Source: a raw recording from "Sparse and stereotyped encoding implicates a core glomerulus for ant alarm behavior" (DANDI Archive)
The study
The authors image the antennal lobe, the brain's first smell centre, in living clonal raider ants (Ooceraea biroi) by two-photon microscopy. They ask how alarm pheromones are represented across its glomeruli and how alike this is between individuals.

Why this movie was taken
It is one of many single-odour recordings, here from the general odorant set; paraffin oil is the negative control elsewhere. The ant is a 55-day-old adult worker (ObirOrco-QF2, 15xQUAS-GCaMP6s, ie1-DsRed). GCaMP6s in olfactory sensory neuron axons brightens as calcium rises. Right antennal lobe; up is lateral, right is anterior, but the picture may be rotated or mirrored. Ethanol (48%) is given from 2.3 to 7.3 s; 40 volumes, about 1.2 s apart, 0 to 47.18 s. Left: fluorescence, dim planes brightened. Right: rise over the first two volumes, black 0% or less to white +185%; falls are not shown. Each frame is a maximum projection of 8 of 33 planes, 15 µm apart (35-140 µm deep), so depth is lost. Pixel 0.385 µm. Sideways shifts were cancelled per plane; depth drift and bleaching were not corrected, and movement can make speckle, patches or bright edges at right. The recording was not chosen for its content and may be uneventful.

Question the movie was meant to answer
Does fluorescence in the antennal lobe change around the ethanol stimulus, and if so where, when and for how long?

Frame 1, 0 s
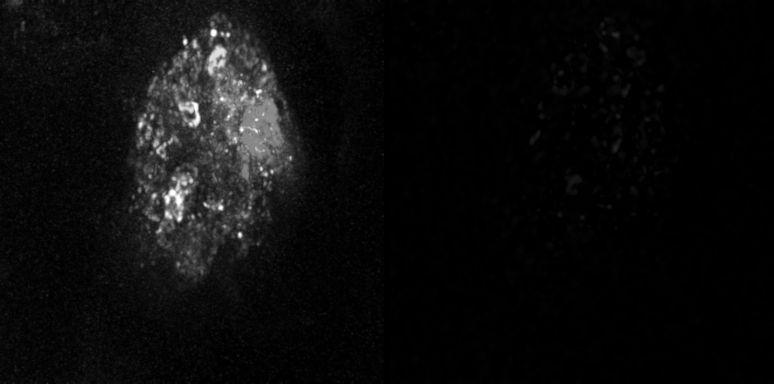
The axon terminals of the olfactory sensory neurons are at rest in this worker's antennal lobe, about 2 s before ethanol arrives. Each neuron sits in the antenna and sends an axon through the antennal nerve into the lobe, where, as known from other insects, axons carrying the same receptor generally converge on one glomerulus and synapse with projection neurons and local interneurons. Clonal raider ants have roughly 500 glomeruli, so an odour is represented by which of them become active. Odour binding to receptor-Orco channels depolarises the neuron; spikes reach the terminals and open calcium channels, and GCaMP6s there brightens. The reporter therefore shows input to the lobe, not its output.

The terminals already fluoresce unevenly: a few ring- or horseshoe-shaped clusters, probably the axon-rich rims of single glomeruli, stand out from a dimmer, granular neuropil. This may reflect reporter level, axon density or resting calcium. The broad, even patch at the anterior edge could be a dense axon tract or terminal field, but its flatness may be clipping. Almost no rise appears, as expected because this volume is half of its own baseline; the faint flecks mark noise or slight movement. The test is whether ethanol recruits particular glomeruli, and for how long.

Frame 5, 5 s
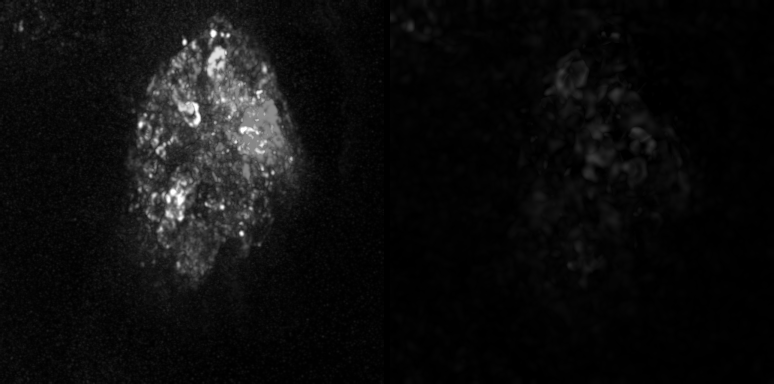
A subset of sensory neuron terminals is probably beginning to respond, about 2.5 s after ethanol onset. By 5 s, GCaMP6s shows a faint rise in rounded, partly ring-shaped territories: one in the lateral lobe toward its posterior side, and a group in the central to anterior lobe. These outlines fit axons ending mainly around the rims of glomeruli, where spikes would let calcium into the terminals. Ethanol may be weakly activating several receptor types, although this movie cannot identify them.

The rise is not a steady build-up: the weaker patches at 2 and 4 s are scattered, and a posterior one at 4 s has faded by 5 s. Odour travel, slow GCaMP6s kinetics and 1.2 s sampling could all contribute to the delay. The brightest resting clusters hardly change, so resting brightness does not predict response. A faint rise outside the lobe means depth drift could contribute, so persistence in the same glomeruli is the next test.

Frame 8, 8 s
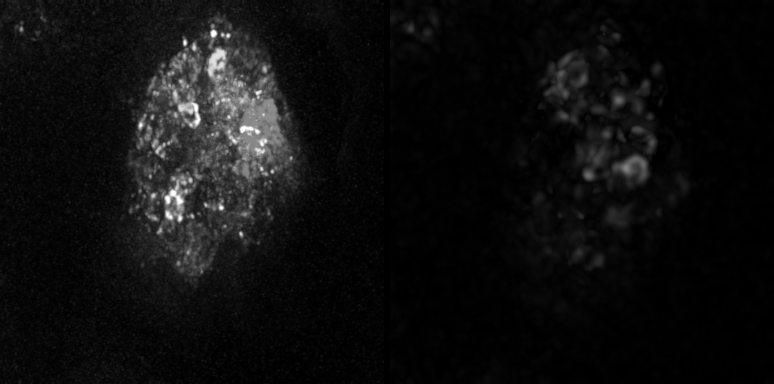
Ethanol is now probably driving a sustained calcium response in a restricted set of sensory neuron terminals. The strongest is in the central anterior lobe, where one territory barely visible at 5 s brightens abruptly by 6 s, strengthens by 7 s and holds its level at 8 s. Its bright rim, inner spot and width of roughly 11 µm suggest terminals of one glomerulus, though overlapping glomeruli at different depths could look the same.

A weaker curved territory immediately lateral to it, already raised at 5 s, stays up through 8 s. The lateral ring and a small neighbour posterior to the strongest site rise more gradually, a weak patch wavers at the medial tip from 6 s, and further weak patches join in the anterolateral lobe by 8 s. Such differences could reflect receptor sensitivity or presynaptic inhibition by local neurons, which is known in other insects. The signal outlasts the odour by about a second, as expected from lingering vapour, calcium clearance and slow GCaMP6s decay.

Repetition in the same outlines strengthens the earlier tentative reading. The rise outside the lobe persists, so drift may still explain some weaker patches.

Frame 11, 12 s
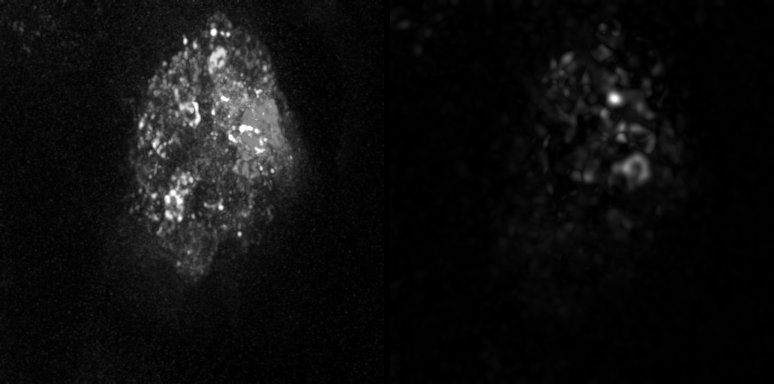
The ethanol response is now splitting into persistent and fading parts, about 5 s after the odour ended. Terminals in the central anterior ring keep their full GCaMP6s rise through 12 s, and the weaker curved territory immediately lateral to it also holds. The diffuse territory just posterior weakens, its small spot dims slightly, and the lateral ring breaks into flecks. Prolonged firing or lingering ethanol could sustain the ring. Indicator decay alone would probably have dimmed it more by now, though overlapping glomeruli complicate this.

A compact site farther lateral, weak at 8 s, climbs to rival the ring by 11 s and then jumps well above it at 12 s. It could be a late-responding terminal cluster or even an off response, but a matching bright point emerges in the fluorescence. Beaded structures beside the anterior patch also change, and a small new spot next to them has brightened since 10 s. Depth movement bringing axon varicosities into a sampled plane is therefore a serious alternative. The rise outside the lobe has largely faded while the ring persists, favouring a neural origin for the ring.

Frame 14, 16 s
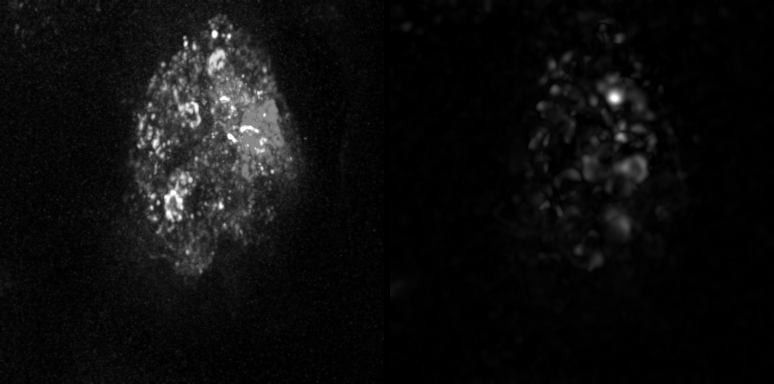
The central anterior terminals still hold most of their GCaMP6s rise, more than three quarters of the peak, at 16 s, almost 9 s after ethanol ended, in the same ring-shaped outline. GCaMP6s usually decays within a few seconds, so a single brief calcium pulse is an unlikely cause. Residual ethanol, prolonged firing or slow calcium clearance could maintain it.

Elsewhere the tissue has probably shifted in depth. Flecks appear together at 13 s along the posterior lobe, and many stay. Such a scattered, step-like change fits axon varicosities entering the sampled planes better than terminals being recruited so late. The patch at the medial tip also returns at 13 s, but it had come and gone since 6 s, so a weak response there remains possible. The compact lateral site stays at its plateau while a weak halo spreads around it, which does not separate late activity from movement.

The territory just posterior to the ring strengthens by 15 s and holds, so it could be a delayed response, though its timing overlaps the shift. A diffuse medial patch, faint at 8 and 13 s, is clearest at 16 s and needs to persist. The shift also makes the ring's persistence less secure evidence of ongoing input than it seemed at 12 s.

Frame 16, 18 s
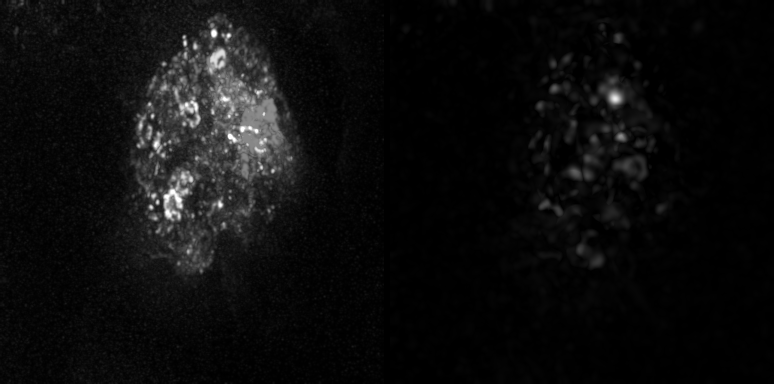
The central anterior terminals are now probably losing calcium, about 10 s after ethanol ended. Their GCaMP6s rise drops by nearly half between 16 and 17 s, then changes little at 18 s, while the ring keeps its outline and its centre darkens. Fading in place fits falling presynaptic input and calcium clearance, with the axon-rich rim of the glomerulus remaining visible longest. The drop is more abrupt than smooth clearance would predict and weaker rises across the lobe dim in the same volume, so a small depth change probably adds to it; bleaching could contribute.

The diffuse medial patch fails the persistence test: it almost disappears by 17 s, too intermittent to count as late recruitment. The territory posterior to the ring holds at 17 s but splits into separate spots by 18 s, which makes a delayed response there less convincing. Flecks along the posterior lobe dim and return between volumes as nearby beaded axons change shape, so the tissue is probably still moving in depth.

The compact lateral site declines only by about a seventh. A static varicosity now in focus would stay nearly as bright, although sustained activity remains possible.

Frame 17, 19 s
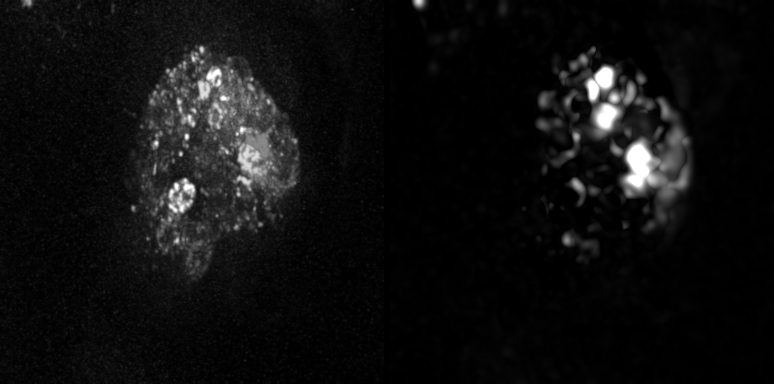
The antennal lobe has probably moved bodily within the head, so the sudden rise at 19 s should not be read as a second wave of sensory input. Between two volumes the lobe's lateral tip retracts medially by roughly 5 µm, its anterior margin bulges, the medial-posterior cluster changes from an irregular ring into a rounded rosette of bright spots, and other axon clusters shift or change shape. Calcium entry would brighten terminals in place without rearranging their anatomy. Mouthpart or other head muscles may have contracted, or gut or haemolymph pressure may have changed, although none of these is visible; free antennal movement is less likely, because this preparation restrains the antennae (PMC11265976).

The strongest rises, in the lateral and central anterior lobe, coincide with bright axon clusters now lying where dimmer neuropil was sampled at baseline. A crescent along the anterior margin and a rise outside the lobe also fit displacement. A real late response could be hidden beneath it, but this comparison cannot reveal one. The central anterior ring is unrecognisable in this volume, so its decay cannot be read here.

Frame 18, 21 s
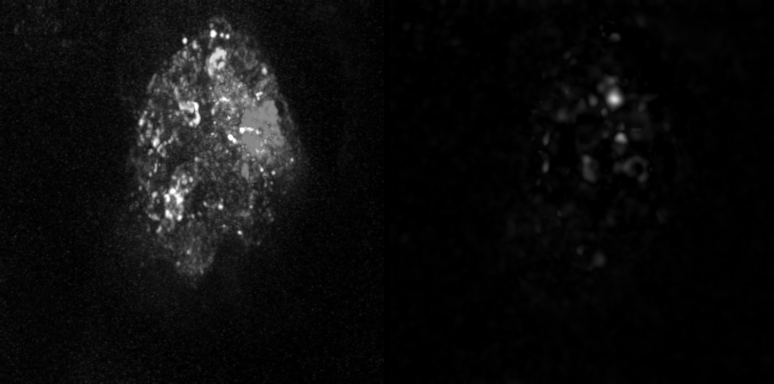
The antennal lobe has sprung back to nearly its earlier position within one volume, supporting brief displacement as the cause of the 19 s surge. The lateral tip extends again, the anterior bulge is gone, and the medial-posterior axon cluster changes from a rosette back to an irregular group. The large rises vanish with this rearrangement, faster than GCaMP6s would be expected to lose so strong a calcium signal. A short muscle contraction or pressure pulse followed by elastic recoil is a plausible cause.

A faint ring reappears in the central anterior lobe. Its weak rim and dark centre, about 13 s after ethanol ended, keep only about a quarter to a third of the peak rise and fit terminals that have cleared most of their calcium, with a weak patch remaining posterior to it. The compact lateral site is again the strongest rise, slightly below its level before the displacement, with a smaller one between it and the ring; lasting activity or a slight residual depth offset could explain both.

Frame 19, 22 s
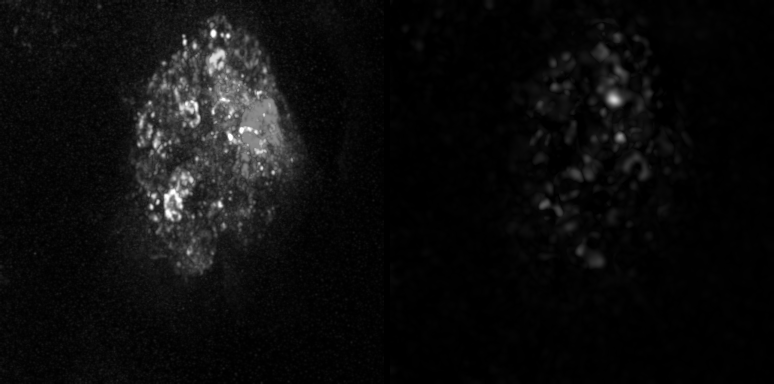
The antennal lobe is probably shifting again, by less than at 19 s, so its recoil at 21 s did not return it to a stable position. Weak rises appear together across the lateral, posterior and medial lobe within one volume. Meanwhile the medial-posterior axon cluster regroups into brighter loops and the medial tip draws in slightly. Fresh sensory input about 15 s after ethanol ended would not rearrange axon clusters, so renewed muscle or pressure movement is more likely, though its source is not visible.

The central anterior ring opens into a horseshoe without clearly brightening. Its terminals may keep some calcium, but a slightly different slice through the same rim could look like this, so its decay cannot be measured here.

The compact lateral site barely changes while its surroundings do. That modestly favours lasting calcium in those terminals over a sharp focus effect, although a large varicosity could tolerate a small shift.

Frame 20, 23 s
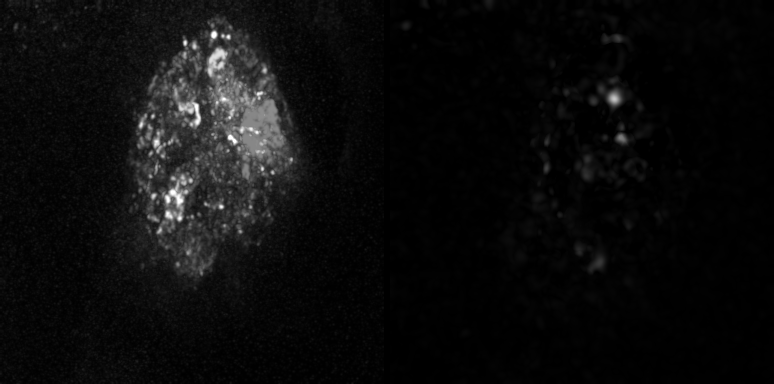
The antennal lobe has mostly settled back toward its resting position, so the scattered rises at 22 s were probably displacement and not new sensory input. They largely vanish within one volume from the lateral and posterior lobe as the medial-posterior axon cluster loosens from loops into an irregular group again. A few elongated flecks along the posterior margin and a weaker patch at the medial tip suggest that the return is incomplete.

With the lobe closer to its baseline position, the central anterior terminals again form a nearly closed but very faint ring, about 16 s after ethanol ended. The calcium rise in these terminals has probably almost cleared, and the horseshoe at 22 s was likely a different slice through the same rim. A weak rounded patch remains posterior to it.

The compact lateral site and its smaller neighbour hold through both the shift and the return. Sustained calcium in those terminals is possible, but a lasting depth offset since baseline could also keep large varicosities bright.

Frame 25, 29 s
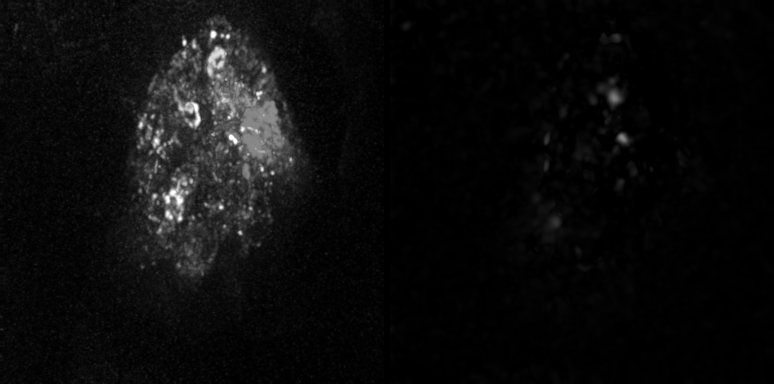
The central anterior terminals have now probably cleared nearly all the calcium that ethanol drove into them. Their faint ring is still traceable at 24 and 27 s, breaks up at 28 s and is reduced to fragments by 29 s, about 22 s after the odour ended. The rounded patch posterior to it splits into small spots and then almost disappears. Gradual loss in place fits calcium being pumped out once input has stopped, although slow depth drift or bleaching could exaggerate it.

Another brief displacement probably explains the scattered rises across the lateral and anterior lobe at 25 s, as most are gone by 27 s. The patch at the medial tip goes with them.

The compact lateral site, briefly brighter at 25 s, is over a third weaker at 29 s than at 23 s and well under half its peak, while its smaller neighbour holds near a constant level. The neighbour therefore looks like a fixed depth offset, whereas slow clearance and slow drift both remain possible for the compact site. A new diffuse patch beside the medial-posterior axon cluster grows from 27 s. So late a start makes a direct ethanol response unlikely, and drift is more plausible.

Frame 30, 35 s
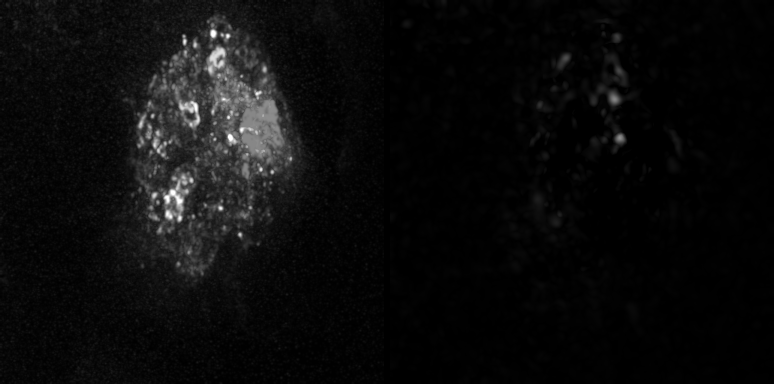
The ethanol-evoked calcium rise in the central anterior terminals has now returned close to baseline, about 27 s after the odour ended. Their last ring fragments shrink through 33 s and leave only a tiny spot at 34 s, with no coherent ring returning at 35 s. Calcium pumping and GCaMP6s unbinding after input stops fit this slow end. Earlier displacements blur its timing, and the lobe's overall fluorescence is by now several percent below its start, so a small remaining rise could be hidden.

The diffuse patch beside the medial-posterior axon cluster weakens by 30 s and then only flickers, so its growth to 29 s was not the start of a sustained late response.

At 35 s, weak rises appear together in the lateral and posterior lobe, with a crescent along the anterior margin as at 19 s. Another small displacement is more likely than renewed sensory input.

The compact lateral site loses its halo by 30 s, dims by more than a third at 34 s and rebounds with this shift to above its level at 33 s, so focus clearly affects it. Its smaller neighbour dips only slightly at 34 s, fitting a lasting depth offset at least as well as activity.

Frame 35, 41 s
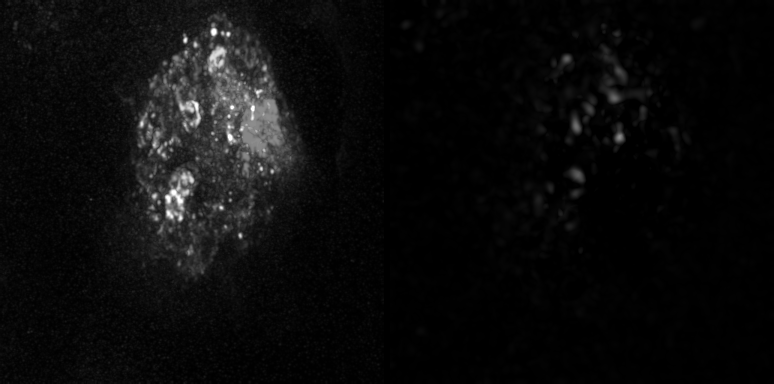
The antennal lobe is probably being displaced again, this time for longer, while the ethanol response stays over. At 36 s weak rises appear together across the lateral, posterior and medial lobe, remain through 39 s, mostly vanish by 40 s and partly return at 41 s. GCaMP6s would not be expected to lose calcium signal from so many terminals within one volume, and the beaded axons beside the anterior patch rearrange meanwhile. Sustained muscle tension or repeated pressure changes could hold the lobe off its resting position, though neither is visible.

The clearest rise, a crescent or ring at the medial-posterior axon cluster, resembles a glomerular rim. Spontaneous input there is possible, but it follows the same on-off course as the scattered rises, so a shifted axon-rich rim is more likely.

The central anterior ring does not return. The compact lateral site and its smaller neighbour persist even at 40 s, which again suggests a lasting depth offset, without excluding sustained calcium.

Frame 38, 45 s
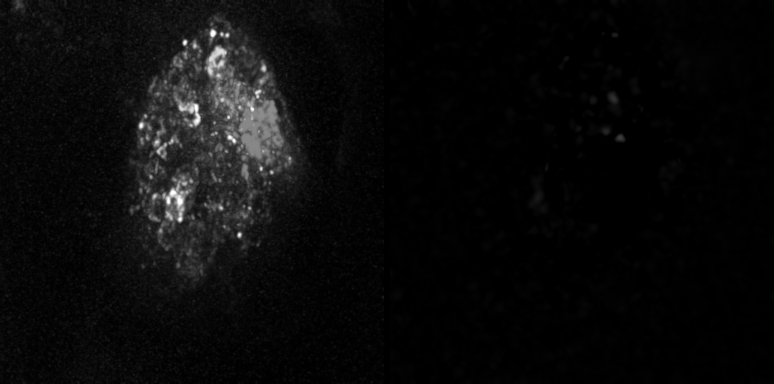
The antennal lobe is probably settling back from its latest displacement, while the ethanol response remains over about 38 s after the odour ended. At 42 s the pattern of rises is rearranged, with new spots along the posterior and medial lobe while others weaken. Most fade at 44 s and are nearly gone by 45 s. Axon clusters change shape at the same time: the loop beside the medial-posterior cluster becomes less distinct, and the beaded axons next to the anterior patch regroup. Relaxing muscle tension or pressure could allow this return, though neither is visible.

The medial-posterior crescent weakens at 42 s just as nearby rises appear, so it did not share their time course as closely as I said at 41 s. Different axons crossing the sampled planes could explain this, but brief spontaneous input remains possible.

The compact lateral site and its smaller neighbour survive but are dimmer at 45 s. Their dimming as the lobe settles suggests focus contributes, although some lasting calcium cannot be excluded.

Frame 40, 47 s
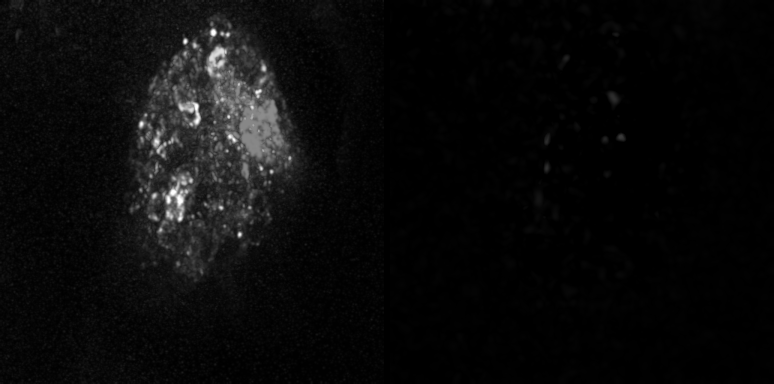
The antennal lobe ends the recording close to rest, with no sign of renewed ethanol-driven input about 40 s after the odour ended. The central anterior terminals show no coherent ring, and the medial-posterior patch thins further. Two elongated flecks return along the posterior lobe at 46 s, where similar flecks lay at 23 to 30 s, and remain at 47 s while neighbouring axon clusters change slightly, so small residual movement of axons through the sampled planes is the likelier cause. Lobe fluorescence is now about a tenth below its start, so bleaching or drift may hide a small remaining rise.

The compact lateral site and its smaller neighbour persist, faintly. A lasting depth offset remains at least as plausible as sustained calcium. A third spot beside them vanishes at 46 s and reappears slightly displaced at 47 s, which suggests shifting varicosities.

Overall, the best-supported response is in one central anterior territory, probably a glomerulus: it rose by 6 s, held until about 16 s and faded by about 34 s. A weaker curved territory lateral to it and a ring in the lateral lobe also rose during the odour. Without a solvent control or a second odour here, this recording alone cannot show that any of them is specific to ethanol.

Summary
Olfactory sensory neurons carry odour information from the antenna to the antennal lobe. Spikes open calcium channels in their terminals, and GCaMP6s there brightens, so the movie reports input to the lobe. At 0 to 2 s the terminals were at rest. Faint rises began by about 5 s. One ring-shaped territory in the central anterior lobe, probably a glomerulus, brightened by 6 s and kept over three quarters of its peak at 16 s, then dropped by nearly half at 17 s. It was a faint, dark-centred ring at 21 s, fragments by 29 s and nearly gone by 34 s, which fits input ending and calcium being cleared. A weaker curved territory just lateral followed a similar course, and one just posterior faded by about 29 s; a ring in the lateral lobe was weaker and briefer. The resting bright clusters hardly responded.

The lobe also moved. Axon clusters rearranged and rises appeared together at 19 s, then largely reversed by 21 s; smaller episodes followed at 22, 25, 35 and 36 to 42 s. By 47 s only faint spots and flecks remained.

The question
The movie answers partly. Fluorescence does change around ethanol: the central anterior ring rises about 3 to 4 s after onset, stays high for roughly 9 s after the odour, and takes until about 34 s to disappear. The frames at 0, 6 to 16, 21 and 35 s show this best. In a second ethanol trial in this ant, the same ring and the lateral ring rise again during the odour, which makes movement an unlikely cause. They also rise to 3-hexanone in this ant, so they are not selective for ethanol. The posterior neighbour is a weaker candidate because its strengthening at 15 s overlapped a probable depth shift. The compact lateral site, the scattered flecks and the 19 s surge cannot be assigned to ethanol. Movement and dimming of the lobe by about a tenth blur the decay time, hidden falls could conceal inhibition, and no solvent trial was compared.

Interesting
1. The central anterior terminals outlast the odour, and their rim outlasts their centre. Input may continue from lingering ethanol, or calcium may clear slowly where axons are dense. I am fairly sure of the persistence, which recurs in the second ethanol trial, less of its cause. Measuring vapour at the antenna while varying pulse length, with faster sampling, would separate these.

2. The compact lateral site climbs mainly after ethanol ends, peaks around 12 to 16 s, then falls slowly and persists faintly to 47 s. It could be a late or off response, but no matching rise appears in the second ethanol trial and its brightness jumps with displacements, so a varicosity moved into focus is likelier. Dense depth sampling and a calcium-insensitive axon marker would decide.

3. The lobe shifts and recoils repeatedly, with the largest event about 12 s after ethanol ended. Muscle contraction or a pressure pulse may cause this. I am fairly sure of the displacement. Similar jumps occur at about 10, 24 and 42 s in this ant's 3-hexanone recording and no comparable mid-recording jump occurs in its second ethanol trial, so a link to ethanol is unlikely. Filming the mouthparts during odour, solvent and no-stimulus trials would test the cause.

